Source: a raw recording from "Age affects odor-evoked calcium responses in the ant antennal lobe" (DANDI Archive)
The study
The authors image the antennal lobe of living clonal raider ants (Ooceraea biroi) by volumetric two-photon microscopy during odour delivery, and ask whether odour coding differs between about two-week-old, nurse-like and two-month-old, forager-like workers.

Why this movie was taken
It is one of many trials covering five general odorants, two alarm pheromones and solvent, at 3% or 48% in paraffin oil; it was not chosen for what it shows. This worker (61 days old, right lobe) received 3% 4-methyl-3-heptanone, an alarm pheromone, triggered from 2.4 to 7.4 s. GCaMP6s in Orco-positive olfactory sensory neurons reports calcium in their axons in the glomeruli. Top row: mean of 4 planes 25-70 µm deep; bottom: mean of 4 planes 85-130 µm deep; glomeruli outside these are missed. Left: fluorescence. Right: dF/F against the first 3 volumes (dark grey none, brighter a rise, black a fall), smoothed. Up is lateral, right anterior, though the picture may be rotated or mirrored. 40 volumes, 1.21 s apart, 0 to 47.18 s; 0.385 µm per pixel. Planes are aligned in x and y only: depth shifts can cause flicker or lobe-wide mottling, and bleaching slow dimming.

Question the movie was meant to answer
Does calcium in the antennal lobe change around this odour delivery in an older ant, and if so where, when and for how long?

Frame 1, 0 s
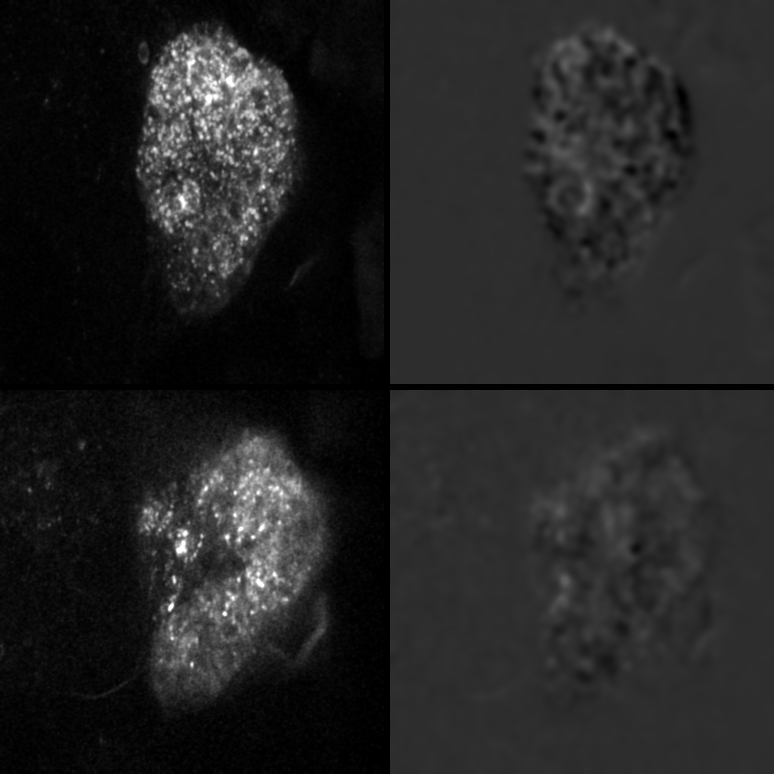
The antennal lobe is the ant's first odour-processing centre. Olfactory sensory neurons send axons from the antenna into it, and in insects those expressing the same odorant receptor generally converge on one glomerulus, where they excite projection neurons and local interneurons. Clonal raider ants have roughly 500 glomeruli. Because GCaMP6s is confined to Orco-positive sensory neurons, this movie reports the input to glomeruli, while their postsynaptic partners stay dark. The test is whether 4-methyl-3-heptanone, an alarm signal, drives calcium into a few glomeruli or many in this forager-aged worker. Earlier work in this species found that alarm pheromones activate only a few.

The odour has not yet been triggered, so the lobe is at rest. Axon terminals already fluoresce, densely and in fine puncta through the superficial neuropil; deeper, they surround a dim core that probably holds few labelled terminals, with brighter clusters toward the nominally posterior edge. This baseline reflects indicator level and axon density as well as resting calcium. The dF/F is a fine mix of small rises and falls with no whole glomerulus standing out. One superficial glomerulus has a raised rim around a darker centre, more likely a slight tissue shift than axon firing.

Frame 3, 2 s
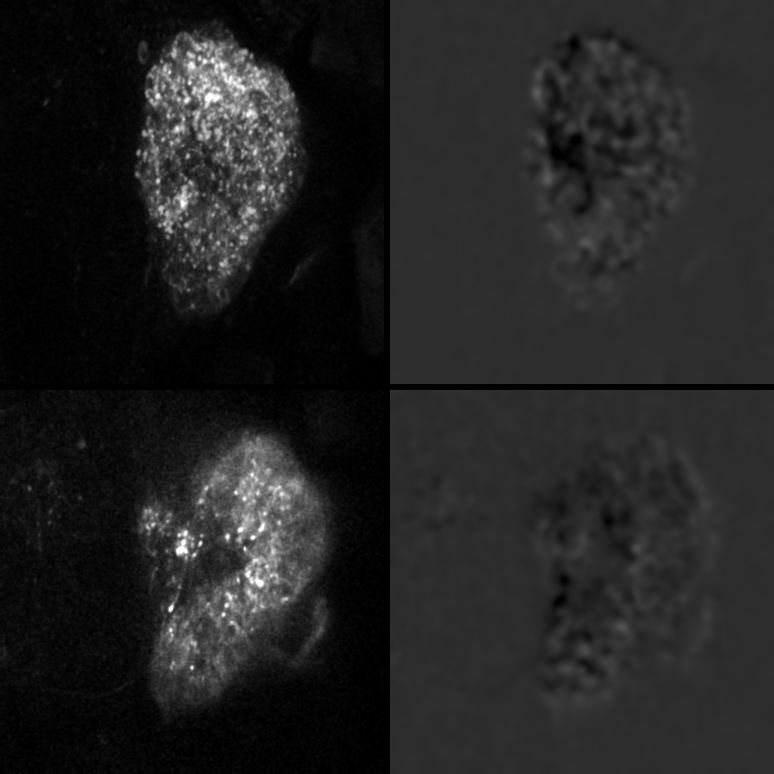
The sensory axons show no odour response yet. This volume coincides with the trigger, and the pheromone must still reach the antenna, enter the sensilla and bind receptors before spikes can load the terminals with calcium. No whole glomerulus has brightened.

The main change is a drop in GCaMP6s signal in a superficial patch toward the nominally posterior side, with smaller dark spots along the deeper posterior edge and around the core. Sensory axons can lose calcium if their receptors or terminals are inhibited, but here the puncta themselves look rearranged, and falls lie beside thin rises along the lobe margin. The tissue has probably moved slightly in depth, bringing different terminals into the imaged planes. The glomerulus with a raised rim at 0 s now has a partly dark rim, which supports the earlier motion reading; because these three volumes define the baseline, a high first value also makes a later one look low.

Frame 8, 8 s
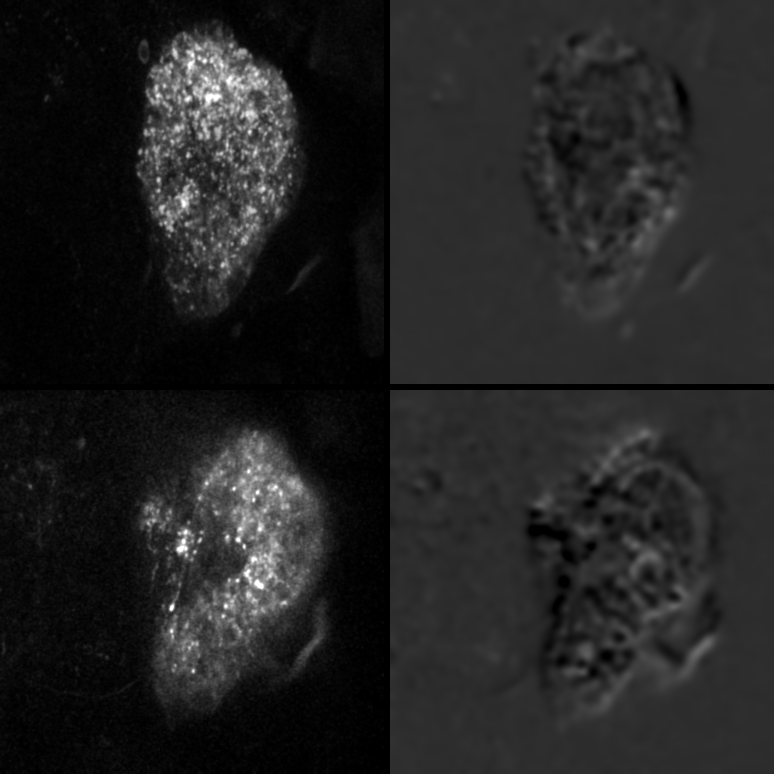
The sensory axons give no clear pheromone response in these planes through the scheduled delivery and just after. Firing Orco neurons should fill a whole glomerulus with calcium and, because GCaMP6s decays slowly, keep it bright over several volumes; none does so convincingly. The best candidate is a small rise on the anterior border of the deep core. It is plain at 4 to 5 s and about 10% above baseline by 8 s, while its surroundings stay flat. It had, however, been brightening since the first volumes, before the odour could act, and by 8 s it is a bright ring around a darker centre, so weak input there remains only possible. The medial deep neuropil also brightens faintly and diffusely at 5 to 6 s, but this is gone by 7 s, too brief for a strong GCaMP6s transient.

The brain itself has probably shifted or deformed, mostly between 5 and 7 s. Thin rises and falls now trace opposite margins of the lobe, strong falls mark the deep posterior clusters, and a curved structure outside the neuropil, perhaps trachea or sheath, shows the same paired edges. Muscle or haemolymph movement could cause this; whether the odour provoked it cannot be told. Responding glomeruli may be unsampled, or 3% may drive too little input to detect.

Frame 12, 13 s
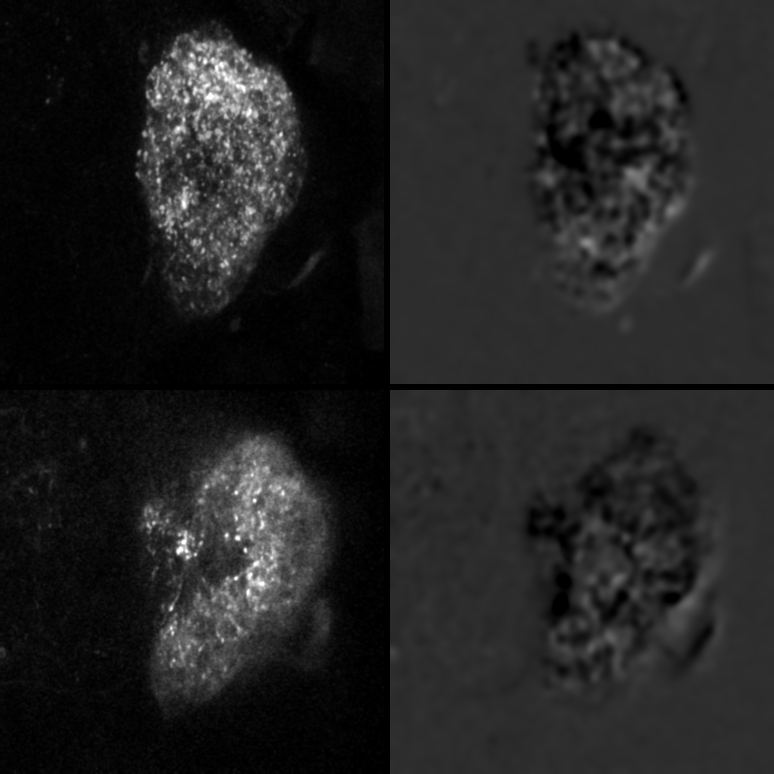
The sensory axons still show no clear calcium response in the 5 to 6 s after the scheduled delivery ended, and the brain seems to have taken up a different position, about which it fluctuates, instead of returning. The thin paired edges along the deep margins mostly fade by 10 s, but falls persist at the deep posterior clusters, where fluorescent terminals remain visible, so those axons need not have gone silent.

The candidate on the anterior border of the deep core changes from a ring to a small, weak patch at 10 to 12 s and is fainter by 13 s. A weak, slowly decaying input is possible. A small superficial rise, slightly anterior of centre, also persists, but it is as strong at 13 s as before, unlike a fading odour response. Rises also string along the superficial anteromedial margin, where a displaced edge would put them.

Depth motion continues: the curved structure outside the deep neuropil switches from rise to fall between 11 and 12 s, and the superficial lobe, already mottled at 10 to 11 s, eases at 12 s and becomes strongly mottled at 13 s as a small ring-shaped structure beside it nearly vanishes. Both weak rises therefore remain uncertain.

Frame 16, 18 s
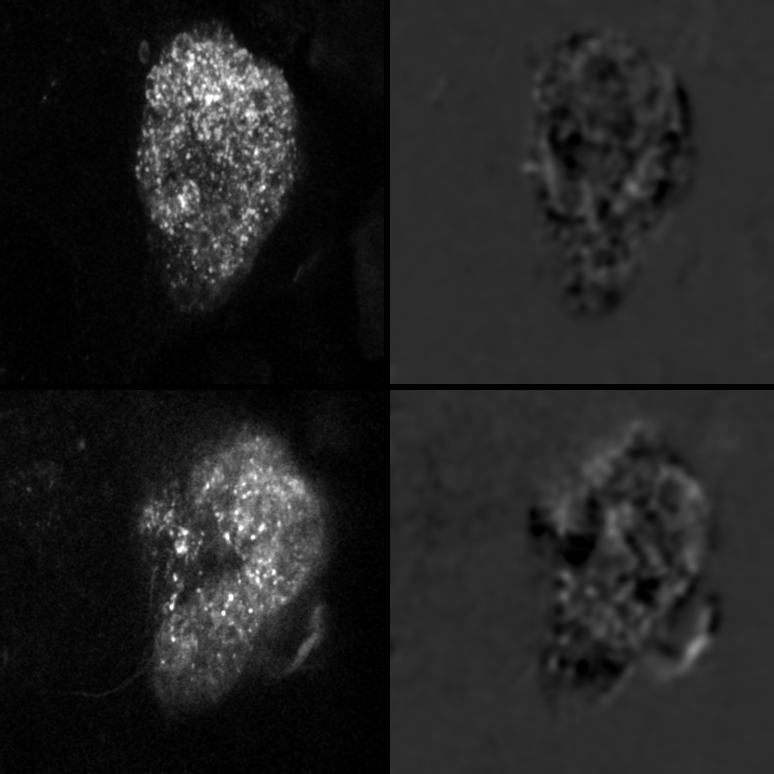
The sensory axons still give no sign of a pheromone response; about 11 s after the scheduled odour ended, the brain makes its largest jump so far. From 13 to 17 s the terminals keep broadly one arrangement, although the tissue around them does not rest: the curved structure outside the deep lobe brightens at 16 s and fades at 17 s, and the rise along the superficial anteromedial margin shrinks at 17 s. The neuropil then reorganises within one volume. The superficial lobe loses much of its mottling and the small ring-shaped structure beside it reappears, so those planes have probably moved partly back toward the baseline depth.

The deep planes do not simply return. The column of falls along the posterior edge breaks up as labelled terminals reappear there, which supports displacement over silenced axons, while a new fall opens beside the core. Rises along the anterolateral margin, one ringing a darker centre, coincide with a sharper curved structure outside the lobe and a fine process emerging posteriorly. Muscle contraction could cause such a jump. The candidate anterior to the core holds nearly steady from 13 to 17 s, without the decay expected after odour-driven input, and weakens only as the tissue jumps.

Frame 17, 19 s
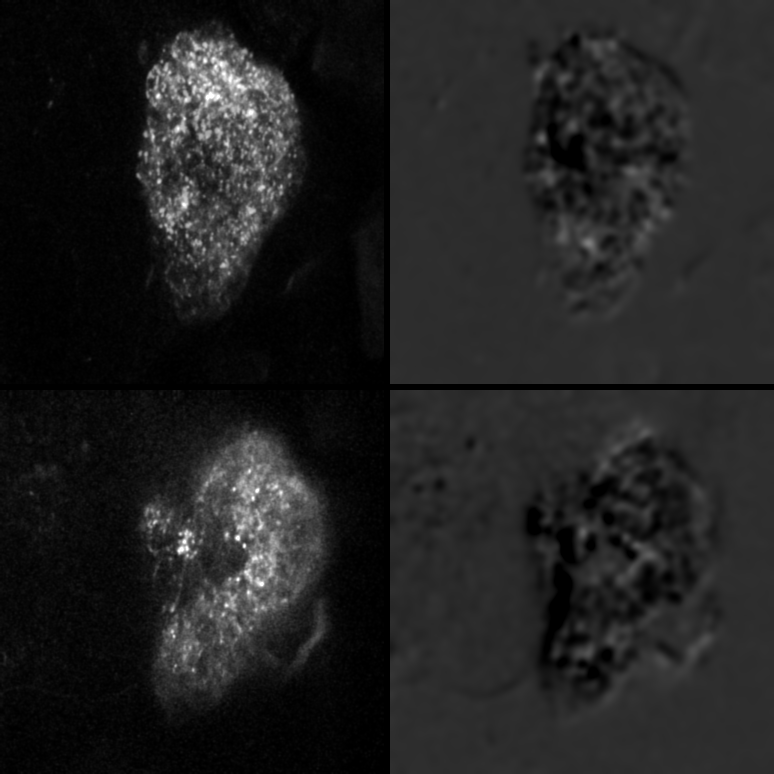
The brain moves again within one volume, largely undoing the 18 s jump, and the sensory axons still show no odour response. Both depths regain nearly the arrangement of 17 s. The superficial lobe turns mottled and the small ring-shaped structure beside it fades, as at 13 s. In the deep planes, the column of falls along the posterior edge re-forms as the terminals that had just reappeared there drop out. The fine posterior process and the brightening of the curved structure outside the lobe also weaken. Faint spots outside the lobe fall too, so the change is not confined to the neuropil, which fits a depth shift better than axon inhibition.

The 18 s jump was therefore probably a brief excursion. A muscle twitch followed by relaxation could produce this, but no muscle is visible. The anterolateral rises shrink to a thin rim, and those beside the core are narrow lines that fill no glomerulus, so neither supports odour-driven input. The candidate's site anterior to the core recovers its brightness along with the position, so that signal follows where the tissue lies.

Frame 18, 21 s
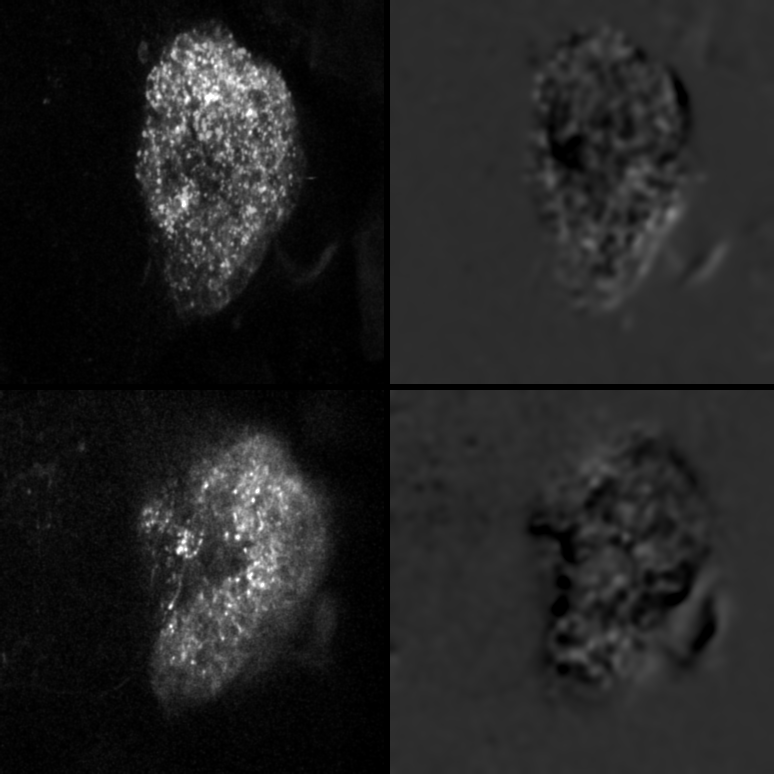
The brain moves again, this time with a clear depth component, and the sensory axons still show no pheromone response 13 to 14 s after the scheduled odour ended. The curved structure outside the lobe fades from the deep planes, leaving a strong fall, while a similar hooked structure sharpens beside the superficial lobe and takes on the same bent outline. If they are the same structure, the tissue here has risen toward the surface relative to the imaged planes. Axon firing would not carry a non-neuropil structure between depths.

The neuropil is displaced too. The superficial lobe regains the rise along its anteromedial margin that had shrunk at 17 to 19 s, with a fall on its anterolateral edge, and its mottling eases slightly. At the deep posterior edge, the column of falls breaks into separate spots as a fine labelled process sharpens, but the deep terminals otherwise keep the arrangement of 13 to 17 s and do not return to that of the 18 s jump. There the curved structure had also sharpened in the deep planes, so the two movements probably carried the brain in different directions. The return at 19 s was not a settling.

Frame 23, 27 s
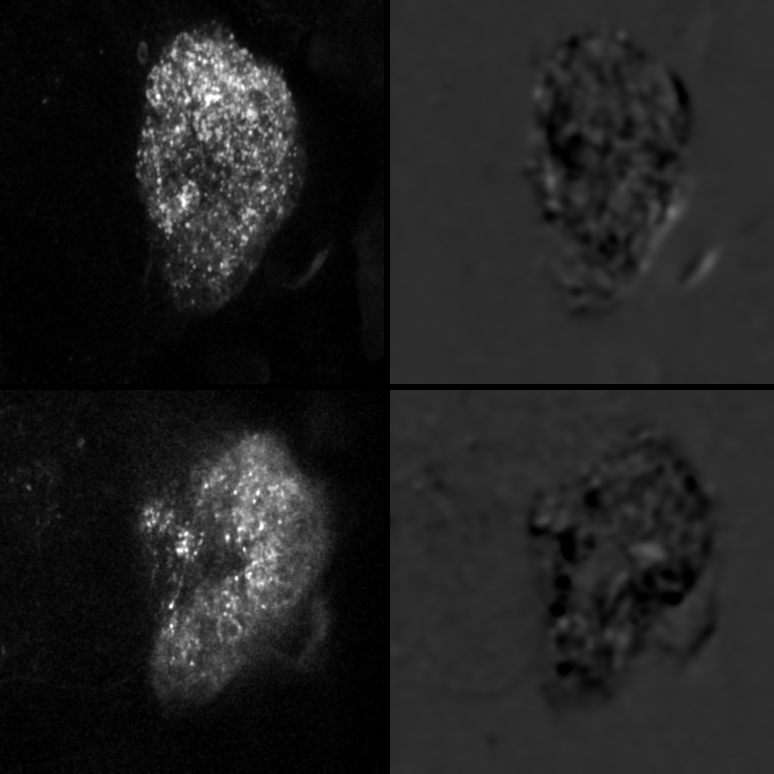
The sensory axons still show no pheromone response about 20 s after the scheduled odour ended, and the brain pauses, then shifts again. From 22 to 24 s the terminals hold nearly still, most clearly in the superficial lobe; the larger rearrangement comes between 25 and 27 s. The hooked structure beside the superficial lobe stays visible until 24 s, nearly vanishes at 25 s and is sharp again by 27 s. Superficial mottling, strong through most of this interval, eases by 27 s while the small ring-shaped structure beside the lobe becomes clear. Repeated muscle or haemolymph movements could do this, though neither is visible.

In the deep planes, a small rise lies on the anterior border of the core at 27 s, at the earlier candidate's site. It is not a new event: the site has stayed slightly raised for most of the time since 8 s, changing shape from volume to volume. Such a plateau shows no GCaMP6s decay after the odour, which makes odour-driven input less likely, though sustained or spontaneous firing cannot be excluded. Falls persist as separate spots along the posterior edge, where bright terminals remain.

The curved structure is visible at both depths and dims in both at 25 s, so the 21 s inference that the tissue had risen is less secure: it may be one structure spanning both, or two.

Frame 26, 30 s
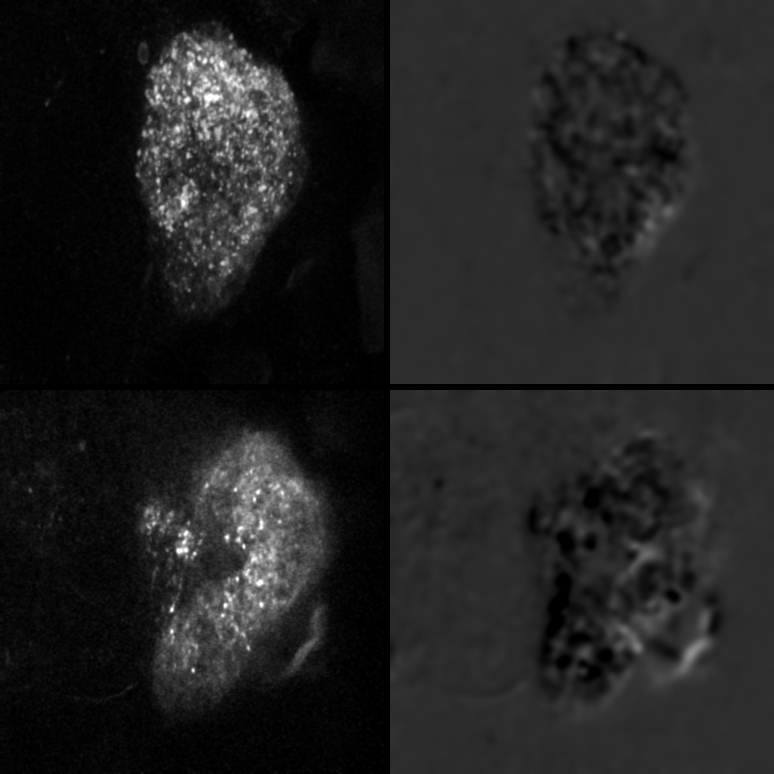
The sensory axons still show no pheromone response about 23 s after the scheduled odour ended, and the brain makes another depth-related shift. The hooked structure beside the superficial lobe is faint at 28 s, returns at 29 s and nearly vanishes at 30 s, just as the curved structure beside the deep lobe sharpens. This is the reverse of the exchange at 21 s, so the tissue here has probably moved deeper relative to the imaged planes. The reciprocity restores some support for one structure crossing depths, although both showed rises at 29 s.

The deep neuropil changes with it. Ring-like arrangements of terminals in its medial part disappear, leaving clustered falls, and the dim core becomes sharper-edged. Different terminals have probably entered the planes.

The rise anterior to the core persists throughout, but narrows from a patch to a branched streak that fills no glomerulus. Displaced bright terminals explain it better than odour-driven input; weak spontaneous firing remains possible.

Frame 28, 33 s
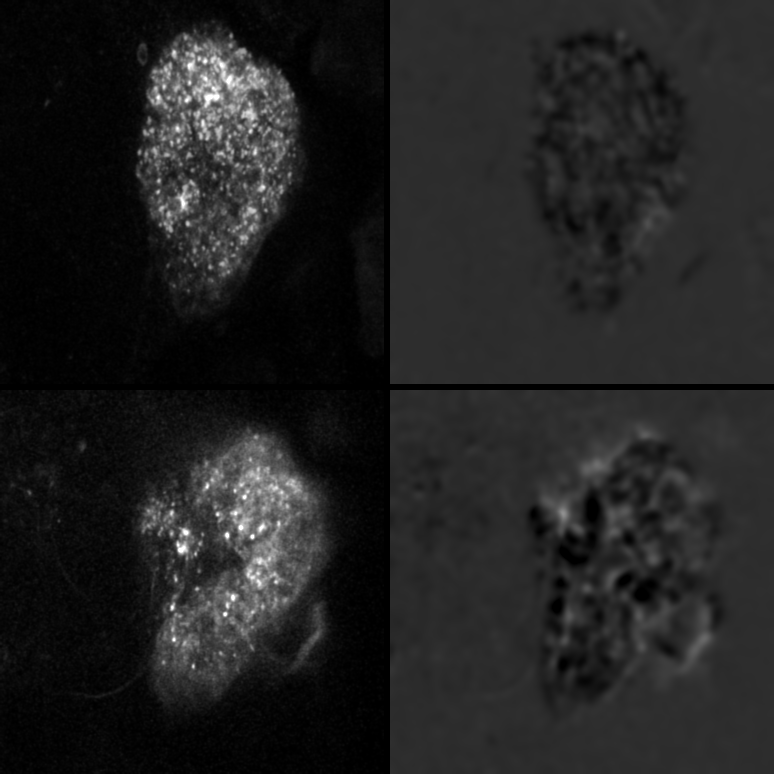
The deep lobe swings back toward its baseline position at 31 s and then jumps away within one volume, and the sensory axons still show no pheromone response about 25 s after the scheduled odour ended. At 31 s the deep paired edges largely disappear, the curved structure beside the lobe weakens and its superficial counterpart faintly reappears. By 33 s this exchange reverses. The deep terminals then take up an arrangement much like that of the brief 18 s jump, with rises in the posterolateral clusters, a fall opening posterior to the core and another anteromedial to it. The superficial lobe does the opposite: it lies further from baseline at 31 s and closest to it at 33 s. The lobe therefore probably tilts or deforms as well as moving in depth. Contraction and relaxation of a muscle is a plausible cause, though none is visible.

The rise anterior to the core is a compact patch at 31 s, when deep displacement is smallest, so weak spontaneous firing there was not excluded. By 33 s it breaks up beside the new anteromedial fall as the terminals rearrange, which fits loss from the imaged planes better than calcium decay alone. New rises trace the lateral margin and ring a darker anterolateral area, as at 18 s, filling no glomerulus. The posterior falls break into spots again as labelled terminals return.

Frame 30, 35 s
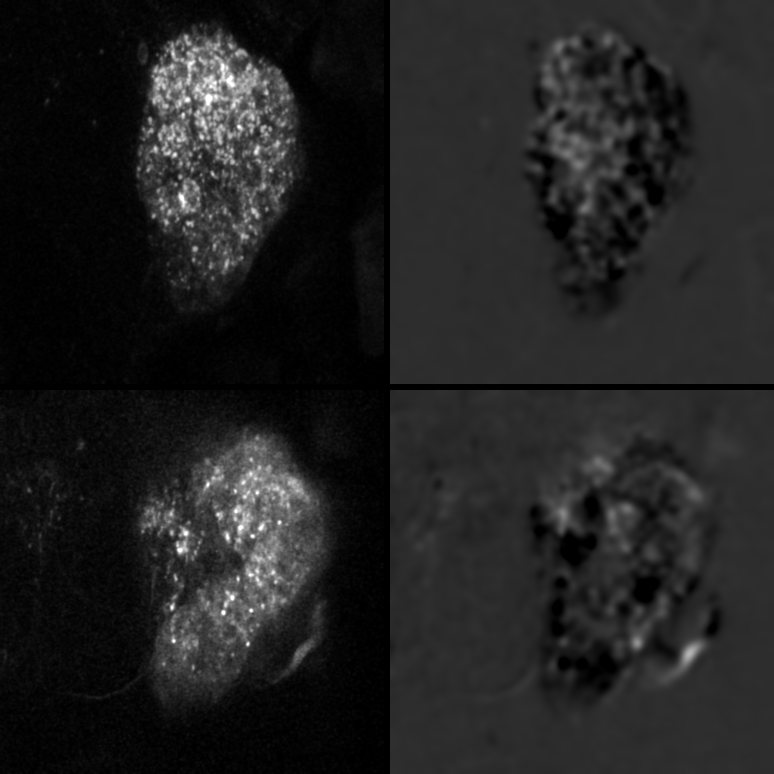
The brain makes another depth-related shift, about 27 to 28 s after the scheduled odour ended, and the sensory axons still show no pheromone response. The deep terminals keep the arrangement they took at 33 s, with posterolateral rises and falls on both sides of the core. At 34 s the curved structure beside the deep lobe weakens as its superficial counterpart faintly returns; at 35 s the exchange reverses and the deep structure brightens strongly. This again fits one structure moving between depths, probably pulled by muscle, though none is visible.

The superficial lobe turns coarsely mottled in that last volume, but with its pattern turned over: the central and posterior terminals, low from 2 to 31 s, now rise, while the medial part, including the small site raised since about 8 s, falls. The superficial tissue has probably passed through its baseline position and is now displaced the other way. The rises are interleaved with falls at the scale of single puncta, so displaced terminals explain them better than firing that fills glomeruli; spontaneous input cannot be excluded. Deep falls remain as separate spots along the posterior edge, while fine puncta and threads appear well beyond the lobe, showing that non-lobe tissue moves too.

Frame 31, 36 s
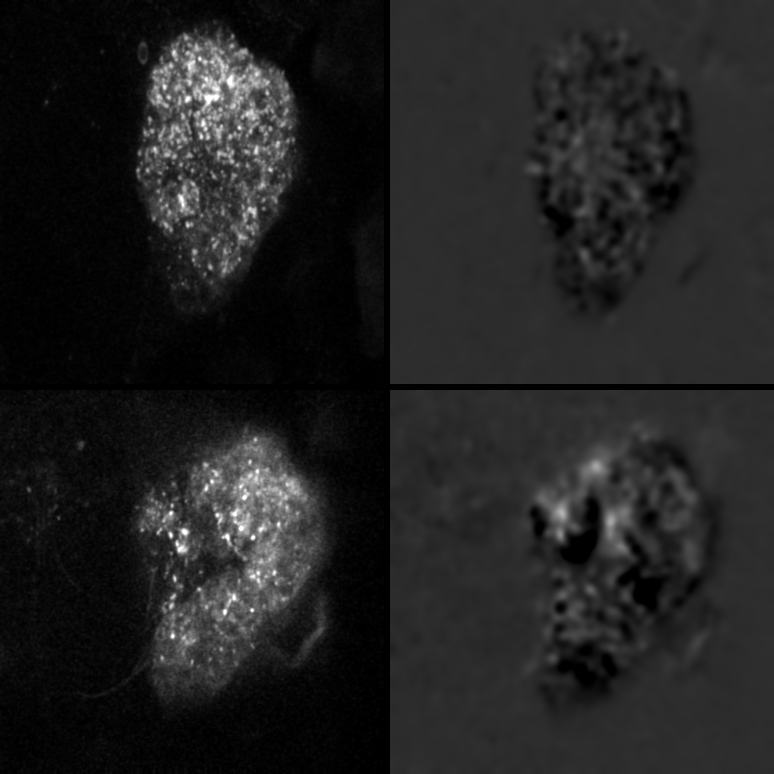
The brain shifts again within one volume, and the sensory axons still show no pheromone response about 29 s after the scheduled odour ended. The superficial lobe loses much of its coarse mottling as the small ring-shaped structure beside it sharpens. Its central and posterior rises shrink markedly in 1.2 s without disappearing, which supports displaced terminals over GCaMP6s decay.

The deep neuropil moves further in the direction taken at 33 s. Falls posterior to the dim core merge into one curved patch, flanked by stronger rises in the posterolateral clusters and on the lateral border of the core. That last rise lies roughly 20 µm lateral to the earlier candidate, whose own site has now fallen below baseline, so it is a different set of terminals. Paired gains and losses along this gap suggest that labelled terminals have moved around it. Weak spontaneous firing remains possible, but an odour response this late is unlikely.

The curved structure beside the deep lobe thins and dims without its superficial counterpart returning. It may lie partly in the unsampled depth between the two sets of planes, so this volume does not strengthen the case for movement between depths.

